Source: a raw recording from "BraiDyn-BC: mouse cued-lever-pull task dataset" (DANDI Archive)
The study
25 water-restricted, head-fixed mice were imaged over 15 training sessions while learning to pull a lever with the right forelimb within 1 s of a tone and hold it for water. The collection was made to relate cortex-wide activity to movement and to behavioural change during learning.

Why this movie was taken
It is one of many routine recordings, not chosen for what it shows, and may be uneventful. Awake female VG1-GC#99 (VGluT1-Cre::Ai162, 132 days), training day 4. GCaMP6s in excitatory neurons reports population calcium, not single cells, through intact skull. Olfactory bulbs top, visual cortex bottom, left hemisphere left. Left panel: blue-excited fluorescence, fixed contrast. Right: blue minus violet dF/F against each pixel's 25th percentile in the clip, -11.9% (black) to +37.4% (white); blood-flow signals may remain on vessels. Each frame averages 9 raw frames (about 0.3 s); clip 0-59.4 s; spatial scale not recorded. Tones (0.2 s): 3.8, 11.4, 33.0 s (successful pulls); 28.6, 39.7, 44.4 s (missed). Water: 4.0, 11.6, 33.7 s. Lever also pulled at other times, mainly 11.6-25.1 and 47.9-58.3 s; licking in many bouts. Motion-corrected by the authors; no bleaching correction stated.

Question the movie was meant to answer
Does activity across dorsal cortex change around tones, pulls, licking, water or body movement, and if so where and when?

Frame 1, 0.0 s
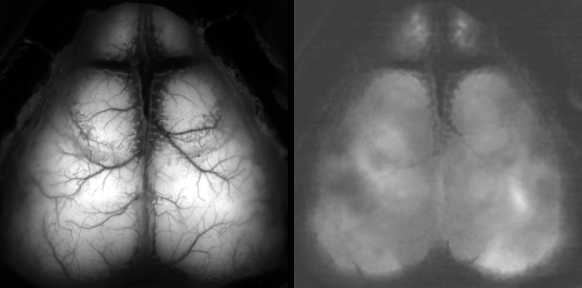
The dorsal cortex of an awake mouse is seen through the intact skull: olfactory bulbs in front, then frontal and motor areas, somatosensory cortex to the side, retrosplenial cortex along the midline and visual cortex behind. Excitatory VGluT1 neurons carry GCaMP6s, which brightens when spiking lets calcium in. Each pixel pools many cell bodies, dendrites and axons, and the sensor's slow decay outlasts the spikes. In trained mice, a tone is expected to recruit auditory and frontal circuits, and a right-forelimb pull mainly left motor and somatosensory cortex, while licking and body movement engage wider areas on both sides. The clip tests this early in learning, at day 4.

Before the first tone, the cortex is already active: most of it sits moderately above its own low baseline, so this is ongoing activity rather than a cue response. It is patchy and asymmetric. The right hemisphere has a compact hot spot in posterior lateral cortex, probably near the barrel–parietal border, and raised signal in posterior visual cortex; the left has a milder patch near the forelimb sensorimotor region and a quieter lateral zone. Both bulbs show small bright foci, perhaps sniff-driven glomerular input to mitral and tufted cells. Whisking or posture could contribute, but one frame cannot tell.

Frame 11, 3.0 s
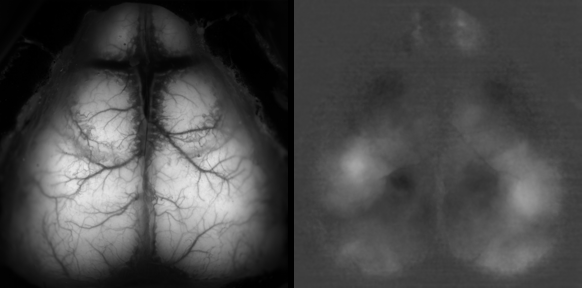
Before any tone or water, the cortex narrows from a widespread active state to a focal one dominated by lateral somatosensory cortex. By 0.6–0.9 s excitatory populations brighten on both sides in frontal, medial parietal and visual cortex and in the bulbs, while the lateral barrel zones stay relatively quiet. Frontal cortex and the bulbs drop out first, by 1.5–1.8 s, while medial parietal and visual cortex stay at roughly 15–25% until about 2.1 s. The load sensor reads nearly twice its session average over 0–2 s, so body movement probably contributes, perhaps with sniffing.

Right posterior lateral cortex, probably barrel cortex, then surges past the display ceiling at 2.1–2.4 s, with a left counterpart near 20% and a weaker band reaching toward medial frontal cortex. In other mouse work, whisker input activates barrel cortex and then whisker motor cortex (PMC6859494), so left-whisker contact or whisking is a reasonable guess; a spontaneous burst is possible. By 3.0 s the right focus has dropped sharply to match a compact left one, while lateral frontal and medial parietal cortex fall to or below baseline. Activity this strong before the cue means that later responses must be judged against a moving background.

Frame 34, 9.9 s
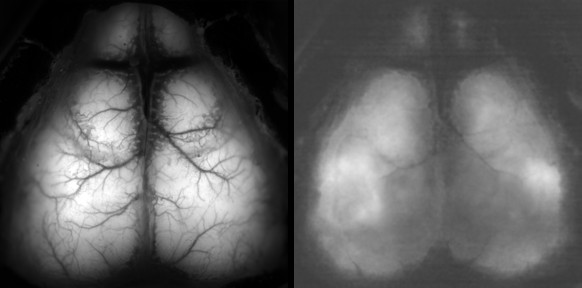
The first rewarded trial recruits much of the dorsal cortex, then activity narrows to a medial–lateral pattern. At 4.2 s, just after tone, pull and water, excitatory populations are raised on both sides, but most strongly in left forelimb sensorimotor cortex, as expected for a right-forelimb pull. Tone, movement, reward and arousal overlap too closely here to separate.

By 5.4 s the peak has moved to paired medial parietal patches, probably hindlimb–trunk or parietal association cortex, and both bulbs brighten. These patches persist through 7.5 s beside an anterolateral frontal band, perhaps orofacial motor cortex engaged by licking. Barrel cortex falls below its baseline, reversing the 3.0 s pattern; reduced whisker drive is plausible, though residual blood-flow signal could deepen the dip.

The cortex is mostly quiet by 8.7 s, then frontal motor and lateral somatosensory areas surge bilaterally at 9.9 s, more broadly than after the rewarded pull. With no tone until 11.4 s, this suggests self-initiated movement, probably including whisking.

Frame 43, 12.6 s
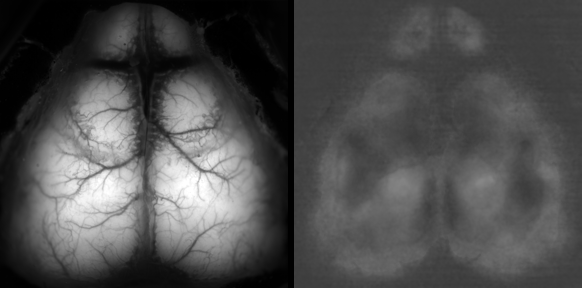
The self-initiated surge does not simply fade. Its peak shifts backward through lateral cortex before the second tone, while the load sensor records its strongest body movement of the clip so far. At 10.2 s, activity on the left hollows out over barrel cortex and leaves a bright rim. By 10.8 s this rim is a band along the posterior barrel border, probably parietal or higher visual cortex, and by 11.4 s a weaker right counterpart stands out. This could be spreading activity or areas recruited in turn. Because the band precedes the tone, it is not a cue response.

Lateral somatosensory cortex falls slightly below baseline by 11.4 s, centred in front of the barrel dip of 6.6 s and so perhaps reaching orofacial cortex; licking had stopped at 10.1 s. Firing there has probably decreased, though a delayed blood-volume rise could deepen the dip. Both bulbs peak around then and fade by 12.0 s, perhaps a sniffing bout.

The rewarded pull brings little: no clear left forelimb focus, unlike the first trial. As licking resumes by 12.0 s, the paired medial parietal patches and a faint anterolateral frontal band return, weaker than before, so this pattern follows both rewards and may reflect licking or posture.

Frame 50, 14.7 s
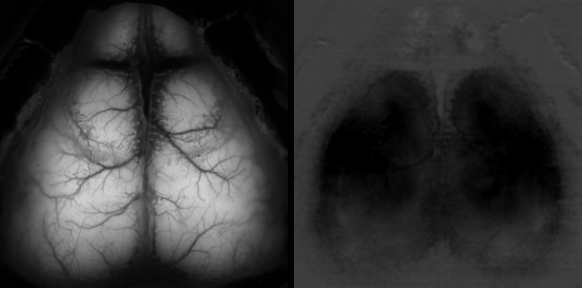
The cortex goes from a brief, shared posterior burst into a deep bilateral trough, with no tone or water to trigger either. The medial parietal patches fade, then by 13.8 s paired wedges behind the barrel fields, probably parietal or higher visual cortex, light up as both bulbs brighten. The 10.8–11.4 s episode had a similar combination, which supports a recurring, self-generated state, perhaps linked to sniffing or whisking.

The wedges fade from 14.1 s while signal sinks well below baseline, deepest in frontal motor and lateral somatosensory cortex; the bulbs fade to near baseline by 14.7 s. The lick sensor falls silent at 13.6 s and body movement drops to about half its average, whereas uncued lever pulling continues to 15.0 s, so losing lick and body drive fits the trough better than stopping the lever. Excitatory firing has probably fallen, with GCaMP6s decay fitting the roughly one-second decline. Raw cortical fluorescence dims somewhat more than the corrected signal, and surface vessels emerge as dark lines, so blood absorption adds to the early dimming without explaining the whole drop. Active inhibition is possible, but inhibitory cells are unlabelled here.

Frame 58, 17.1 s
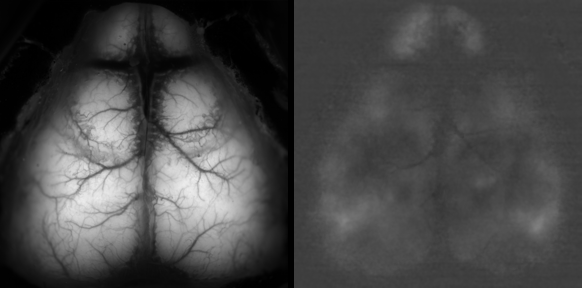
The cortex leaves its trough through a sequence that runs from front and side to back, with no tone or water nearby but as the lick sensor and the lever become active again at 15.3 s. Medial cortex recovers first, at 15.0 s, while lateral somatosensory cortex stays deeply suppressed. By 15.6 s frontal motor areas and paired far-lateral patches, probably lateral barrel or secondary somatosensory cortex, rise modestly above baseline. Such a fast rebound favours renewed excitatory spiking over vessels simply relaxing, although surface vessels and the midline sinus briefly turn bright, so blood signal still contributes.

Activity then sharpens into anterolateral frontal and lateral foci, with medial parietal patches added by 16.2 s as visual cortex dips. These fade while the wedges behind the barrel fields and both bulbs brighten by 17.1 s. This third wedge–bulb pairing strengthens the recurring-state idea. The bulbs were below baseline until about 16.2 s, so they join late. Renewed licking during the uncued pulls is a likely driver of the frontal and lateral rise, perhaps with whisking and sniffing; the near-symmetry argues against right-forelimb drive alone.

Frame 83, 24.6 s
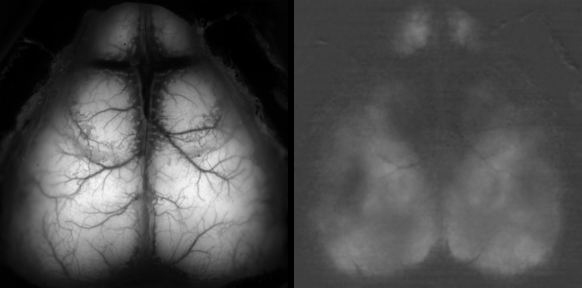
The cortex runs through a full cycle here, including a second deep bilateral trough, before a strong frontal surge, again without tone or water. The wedges and bulbs peak together at 17.4–17.7 s, frontal and lateral cortex dip at 18.3 s, and then paired medial frontal foci, probably secondary motor cortex, flash to about 12% at 18.6–18.9 s as pulling and licking near their pause. By 20.4 s nearly all cortex sinks, to about -9% in frontal, sensorimotor and parietal areas, in a gap in licking and pulling. Signal recovers by 21.0 s, as both resume. A small right medial parietal focus persists through 21.9 s, which suggests postural input or local activity.

Frontal, lateral and visual cortex rise together by 22.2 s, and anterolateral frontal cortex peaks at 22.8–23.4 s, sparing a medial frontal strip. The symmetry suits the ongoing licking or whole-body effort better than right-forelimb drive alone; faint motion edges outside the brain support movement. By 24.6 s frontal activity has collapsed, while parietal and visual cortex and both bulbs stay raised. This front-to-back order resembles 9.9–11.4 s, but posterior recruitment is broader here.

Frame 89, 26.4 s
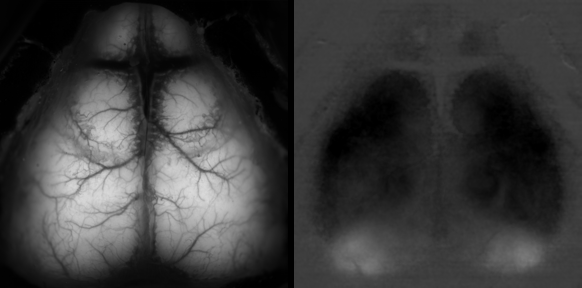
The cortex passes from a shared active state into its third deep bilateral trough, which spares visual cortex. By 25.2 s frontal motor areas rejoin the already raised parietal cortex, and paired far-lateral somatosensory patches and posterior visual cortex brighten, with both bulbs still raised. Activity then fails from front to back: frontal cortex weakens by 25.5 s and is below baseline by 25.8 s, and frontal and lateral somatosensory signal plunges by 26.4 s as parietal cortex and the bulbs also fall.

The uncued pulls end around 25.1 s and licking stops at 25.5 s. The 14.7 s trough occurred amid pulling, but all three troughs fall in pauses of licking, so lost orofacial drive and feedback is the better candidate. Excitatory firing has probably dropped, with slow GCaMP6s decay shaping the fall; raw fluorescence falls by about as much as the corrected signal, so added blood absorption is not needed to explain it. Paired visual patches, fading but still well above baseline, show that the shutdown is regional. Ongoing visual input or an internal visual rhythm could sustain them.

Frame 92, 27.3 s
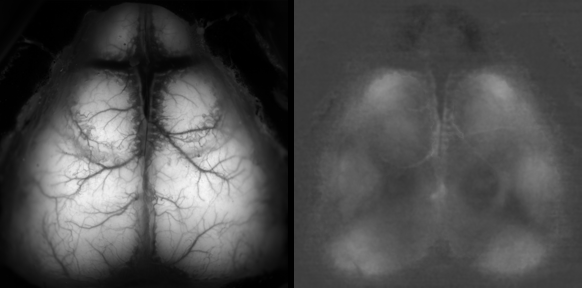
The cortex bottoms out and rebounds within about 0.6 s, repeating the recovery order that followed the 14.7 s trough, again with no tone or water. At 26.7 s lateral frontal and somatosensory cortex sink to the display floor, while medial frontal cortex already begins to recover. By 27.0 s paired anterolateral frontal patches, probably orofacial motor cortex, stand above baseline although lateral somatosensory cortex remains suppressed. Far-lateral somatosensory patches follow by 27.3 s, as the visual patches, which had been fading, brighten again.

The lick sensor becomes active again at 27.1 s, just as the anterolateral patches switch on. This area matches the tongue–jaw motor region mapped in other mice (PMC6859494), so renewed licking is the likeliest trigger, with whisking possible; the lever is still. Such a fast, regionally ordered rise suggests renewed synchronous excitatory spiking, though brightened midline vessels show that blood signal still contributes. Both bulbs stay below baseline, so frontal re-engagement does not need raised bulb activity; earlier, the bulbs joined only later.

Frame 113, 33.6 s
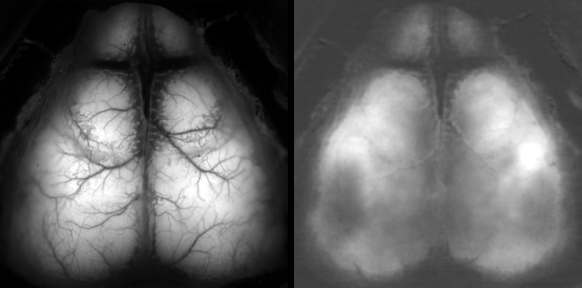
The cortex repeats its frontal-to-posterior cycle through a missed tone, then enters the third rewarded trial already rebounding. At 28.2 s, before the tone, a lateral sensorimotor band is active, stronger on the right. By 29.4 s, after the missed tone (28.6 s), paired medial parietal patches and the bulbs stand out. With no water given, these patches cannot require reward, which weakens the earlier link; the mouse was licking here too, so licking, posture or a recurring internal sequence fits better.

Activity shifts to posterior cortex by 30.6 s, more strongly on the left. After licking stops at 29.8 s, frontal and far-lateral cortex fall below baseline by 31.5 s while visual cortex stays raised, a shallower version of the 26.4 s trough. Frontal and lateral populations recover abruptly at 32.1 s, as licking resumes and before the 33.0 s tone.

By 33.6 s, around the pull and water onset, both sides surge, with a right far-lateral peak, probably orofacial or whisker somatosensory cortex. That favours whole-body or orofacial engagement over forelimb drive alone; the tone may add to a rise already under way.

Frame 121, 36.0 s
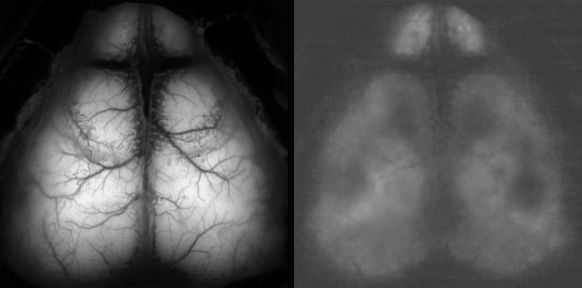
The third rewarded trial runs its course as a brief sensorimotor surge, then paired medial parietal activity, then the olfactory bulbs. Frontal and far-lateral populations peak at 33.9 s, just after water, with the left far-lateral area now bright beside the stronger right one. That bilateral peak fits the recorded licking and strong body movement added to the pull; licking, like the rise itself, began before water.

By 34.5 s the frontal surge has fallen to about half. Raw fluorescence falls about as much as the corrected signal, so a steep drop in firing explains it better than changing blood absorption. Medial parietal patches persist through 35.1 s, more strongly on the left, while barrel and medial frontal cortex stay comparatively low. These patches have now followed all three rewards, so a consummatory posture or licking state is plausible, though the missed trial shows that reward is not required.

Both bulbs brighten abruptly by 35.7 s as weak activity spreads behind the barrel fields, again joining late. Their small bright foci suggest glomerular input, probably from sniffing. No trough has followed by 36.0 s, while licking still continues.

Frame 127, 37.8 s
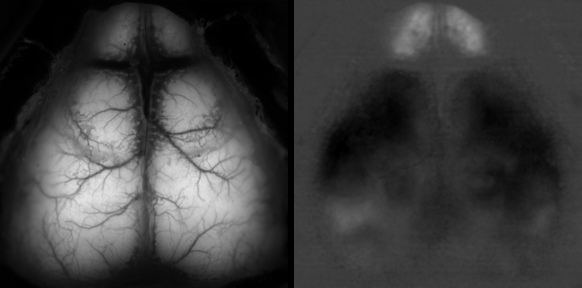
The cortex enters its fourth deep bilateral trough with no tone or water nearby, about a second after licking stops at 36.4 s. First, broad activity narrows to wedges behind the barrel fields, stronger on the left, which brighten from 36.6 to 37.2 s while both bulbs climb to among their highest levels of the clip. This repeats the wedge–bulb pairing seen before the 14.7 s trough. Small paired medial frontal strips also emerge, left first.

Lateral frontal cortex weakens by 37.2 s, then plunges with lateral somatosensory cortex by 37.5 s; parietal cortex and the wedges follow by 37.8 s. A synchronous drop in excitatory firing is likely; raw fluorescence falls no more than the corrected signal, so extra blood absorption does not account for it. Falling outside the main uncued pulling periods, it further weakens lost lever drive as the cause and supports the end of licking instead.

The bulbs are falling but still clearly raised at 37.8 s, later than in the earlier troughs, so their input, perhaps from sniffing, outlasts sensorimotor activity.

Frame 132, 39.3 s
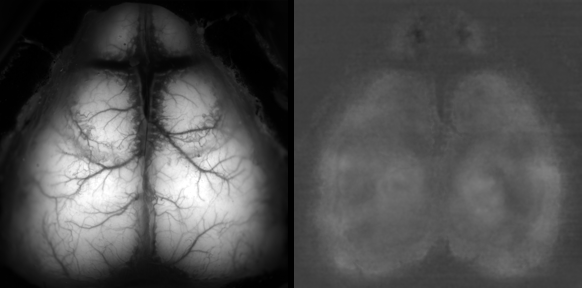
The cortex finishes its fourth trough and rebounds almost everywhere, ahead of the 39.7 s tone, so the rise is not a cue response. By 38.4 s the suppression has spread backward: the posterior wedges are lost and visual cortex dips below baseline, whereas it was spared at 26.4 s. Both bulbs fade over the same 0.6 s and fall below baseline in small medial spots by 38.7–39.0 s. Their brightness at 37.8 s therefore looks like a delayed decline rather than lasting independence from the cortex.

Recovery is abrupt between 38.4 and 38.7 s, with anterolateral frontal cortex leading, as after earlier troughs, and the lick sensor becomes active at 38.6 s. Far-lateral and medial parietal cortex, strongest on the right, follow by 39.0 s, and posterior cortex by 39.3 s, with parts of the barrel fields lagging. Synchronous excitatory spiking is the likely driver, probably tied to this short licking bout. Surface vessels turn bright at 38.7 s and then fade, so blood signal contributes. This rebound is broader and more even than the earlier focal ones.

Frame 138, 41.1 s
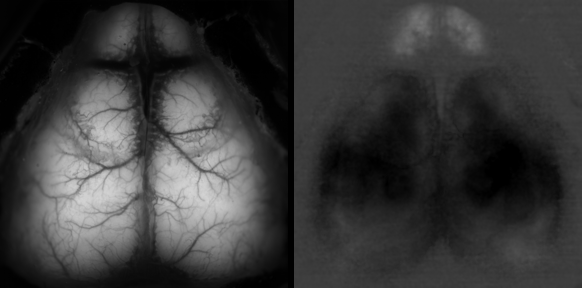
The cortex drops from its rebound into a fifth deep bilateral trough, spanning a missed tone (39.7 s) without a clear focal cue response. Parietal and posterior cortex strengthen around 39.6 s and the bulbs switch on abruptly, too close to the tone to rule out a contribution. Frontal cortex weakens first; by 39.9 s activity favours parietal and visual areas and the wedges behind the barrel fields, then most of it collapses by 40.2 s. Small paired medial frontal strips briefly outlast their surroundings.

Frontal and lateral somatosensory cortex sink deepest by 40.8–41.1 s, taking medial parietal cortex with them, while right posterior lateral cortex stays near baseline. Licking had stopped at 39.3 s, so this trough also falls in a licking pause, although body load is not low. Reduced excitatory firing is likely; raw fluorescence dims ahead of the corrected signal and vessels appear dark at 39.9–40.5 s, so blood absorption adds to the early dimming. The bulbs stay bright, only slightly faded, perhaps sustained by sniffing. Gaps between trough minima have ranged from about 3 to 12 s, which argues against a fixed slow rhythm. Earlier troughs needed no tone, so the missed cue is not a necessary trigger.

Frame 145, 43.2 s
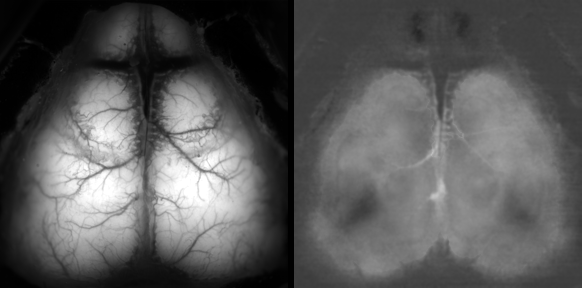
The cortex climbs out of its fifth trough in two steps: a partial recovery that stalls, then a near-global surge that begins about 1.5 s before the 44.4 s tone and so is not a cue response. Suppression is still deep in lateral somatosensory cortex at 41.4 s. Frontal and medial cortex recover first, reaching slightly above baseline by 42.0 s beside a small left far-lateral focus, then sink again by 42.6 s. No licks are recorded during this failed recovery. Round medial parietal patches, in about the place that lit up after rewards, stay strongly suppressed, so these areas can also lag as a distinct unit.

From 42.9 to 43.2 s, as the lick sensor becomes active again, almost all cortex rises and raw fluorescence brightens; only the posterior barrel fields clearly lag. Synchronous excitatory spiking with licking is likely. Raw fluorescence rises more than the corrected signal, and bright surface veins and midline sinus suggest that reduced blood absorption inflates this even rise.

Both bulbs collapse below baseline between 41.4 and 41.7 s and stay there, again trailing the cortical fall.

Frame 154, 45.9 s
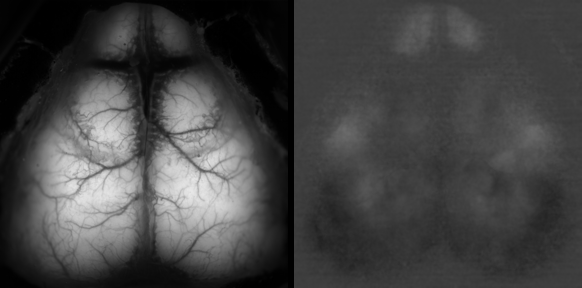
The cortex turns its near-global surge into the familiar frontal-to-parietal sequence, which runs through the missed 44.4 s tone without a distinct cue response. Frontal and far-lateral somatosensory cortex strengthen by 43.8 s, while medial frontal strips and barrel fields lag. Frontal signal then fades, and paired medial parietal patches, already visible at 43.8 s on the left, dominate both sides by 45.0 s. Starting before the tone and with no water given, they again require neither cue nor reward; the mouse is licking throughout and body load is high, so licking or posture is the likeliest source, with an internal sequence possible.

Both bulbs recover from 43.8 s, rim before medial spots, and are clearly raised by 45.0 s, again trailing the cortex, perhaps with sniffing.

Once licking stops at 45.0 s, medial frontal cortex dips sharply at 45.6 s but is back near baseline by 45.9 s, as the parietal patches fade and posterior lateral cortex falls below baseline. Paired far-lateral foci remain weakly active, possibly from orofacial or whisker input. Excitatory activity is thus winding down region by region, so far without the deep frontal trough seen earlier.

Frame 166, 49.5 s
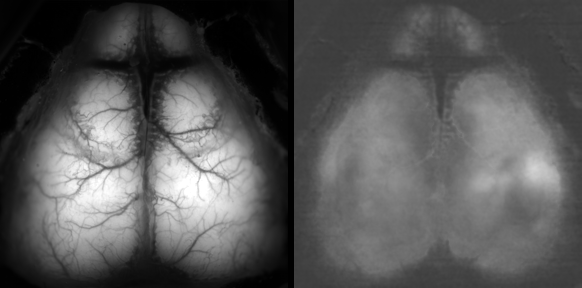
The cortex falls into a sixth deep bilateral trough, rebounds, then ends in a strongly one-sided burst. By 46.5 s frontal, lateral somatosensory and medial parietal populations are far below baseline, and by 46.8 s the cortex reaches its lowest average of the clip so far, in a licking pause with very little body movement. Medial frontal cortex recovers by 47.1 s while lateral cortex stays suppressed, and anterior cortex is raised by 47.4–47.7 s, around the return of licking (47.6 s) and just before the uncued pulls resume. Renewed excitatory spiking is likely, although bright surface veins show a blood contribution. Both bulbs again trail, lowest around 46.8–47.4 s and bright by 48.9 s, when activity has shifted backward and frontal patches dip.

By 49.5 s most cortex rises again, with an intense right lateral focus, probably barrel or orofacial cortex, joined by a right parietal patch already visible at 48.9 s. Right-forelimb pulling should favour the left hemisphere, so left whisker or face contact, left-limb movement or a spontaneous burst fits better, recalling 2.1–2.4 s.

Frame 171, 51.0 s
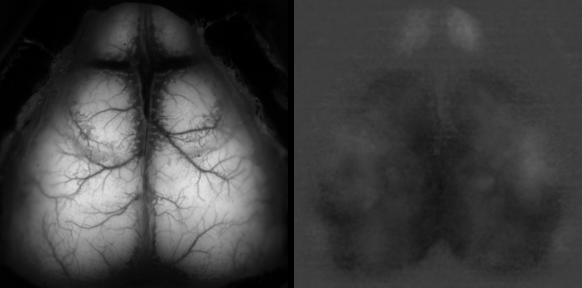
The one-sided burst grows into a bilateral but right-dominated lateral–frontal event, then the cortex slides into a seventh trough. The right far-lateral focus passes the display ceiling at 49.8–50.1 s, while a weaker left counterpart and frontal patches, brighter on the right, stand out. Posterior lateral cortex just behind the focus stays comparatively quiet. In other mouse work, stimulating whiskers or tongue–jaw activates lateral somatosensory cortex and then frontal motor cortex (PMC6859494), so left-face or whisker contact remains a good guess, with the mouse licking at the time. It fits better than right-forelimb pulling alone, even amid uncued pulls.

Both foci fade from 50.4 s, just as pulling (50.1 s) and licking (50.3 s) stop, and by 51.0 s most cortex is below baseline, deepest along the midline and posterior margins. Lateral somatosensory cortex remains near baseline, strongest on the right, unlike earlier troughs that were deepest there. Lingering GCaMP6s signal or continuing sensory input could explain this. Raw fluorescence dims a little more than the corrected signal, so blood absorption may add slightly to the fall. The bulbs nearly fade at 49.8 s, then partly recover and outlast the cortex, perhaps with sniffing.

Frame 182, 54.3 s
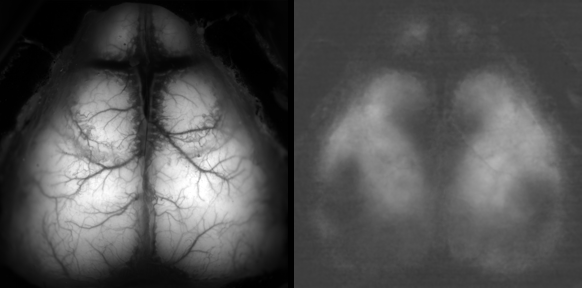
The cortex passes through a two-dip seventh trough and rebounds in a front-to-back sequence, without tone or water. By 51.6 s lateral frontal and somatosensory populations are deeply suppressed, so the lateral sparing noted at 51.0 s was only a delay. Medial frontal cortex recovers first, slightly above baseline by 52.2 s, while round medial parietal patches and the posterior barrel border remain dark, again lagging as distinct units. At 52.5 s lateral frontal, medial parietal and posterior barrel cortex sink again to the display floor.

Frontal motor cortex then surges on both sides within one 0.3 s frame, from about -5% to over 30% anterolaterally at 52.8 s, as uncued pulling (52.8 s) and licking (52.9 s) restart. Activity reaches lateral cortex by 53.1 s, and by 54.3 s a band links anterolateral frontal, sensorimotor and medial parietal cortex, sparing medial frontal and posterior barrel areas. Successive excitatory recruitment is likely. The symmetry and anterolateral start suit licking better than right-forelimb drive alone; faint motion edges outside the brain support movement. Bright vessels show a blood contribution.

The bulbs are below baseline during the frontal surge, then regain small foci, left stronger, again trailing the cortex.

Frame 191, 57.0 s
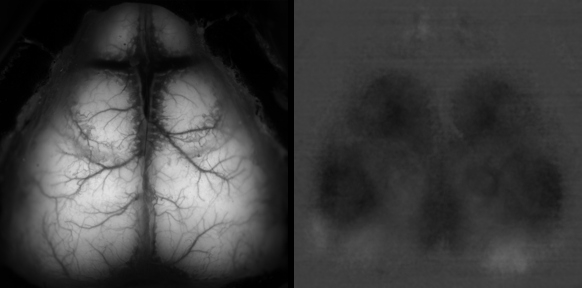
The cortex holds its frontal–sensorimotor–parietal state for almost 2 s, then drops into a brief, shallow bilateral dip, with no tone or water. GCaMP6s decay alone would not sustain this plateau, so excitatory neurons probably keep firing; licking is recorded throughout and body load is more than twice its average. A small right medial parietal focus peaks at 55.2 s, and by 55.8–56.1 s activity also fills visual cortex and the posterior margins, while medial frontal cortex and the barrel fields stay relatively quiet.

Medial frontal cortex leads the fall at 56.4 s, when a left posterolateral focus and parietal patches linger. By 57.0 s frontal, barrel and retrosplenial areas are lowest, but only by about 5–6%, roughly half the depth of the earlier troughs. Raw fluorescence falls as much as the corrected signal, so added blood absorption is not needed. Visual cortex is partly spared, most clearly on the right, as at 26.4 s. This dip comes before licking ends at 57.3 s, so a brief fall does not require a recorded pause.

The bulbs flare at 54.6 s, fade, partly return at 56.1 s and stay faintly active, mainly left.

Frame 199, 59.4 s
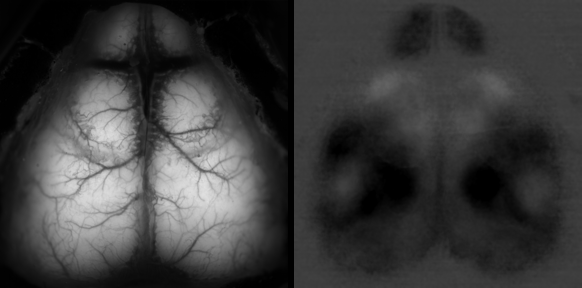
The cortex rebounds only briefly, then falls into an eighth deep bilateral trough and is just partly recovered when the clip ends. Anterolateral frontal populations, probably including orofacial motor cortex, surge by 57.3 s while barrel cortex stays suppressed; bright surface veins show a blood contribution. By 57.9 s the frontal surge is gone and paired foci at the lateral edge of the barrel fields and a right visual patch remain, possibly from whisker or visual input. Lateral frontal, somatosensory and medial parietal cortex then sink to the display floor by 58.5 s, sparing medial frontal cortex. Licking ended at 57.3 s, while uncued pulling ran on to 58.3 s, so forelimb effort alone does not hold the cortex up. Excitatory firing has probably dropped; raw fluorescence falls less than the corrected signal, so added blood absorption is not the cause.

Frontal cortex rebounds by 59.1 s with no lever pull, no lick and very little body movement recorded, so it does not require these movements. It fades by 59.4 s, while round medial parietal patches and the posterior barrel border remain dark, again lagging as units. The bulbs stay below baseline from 57.6 s.

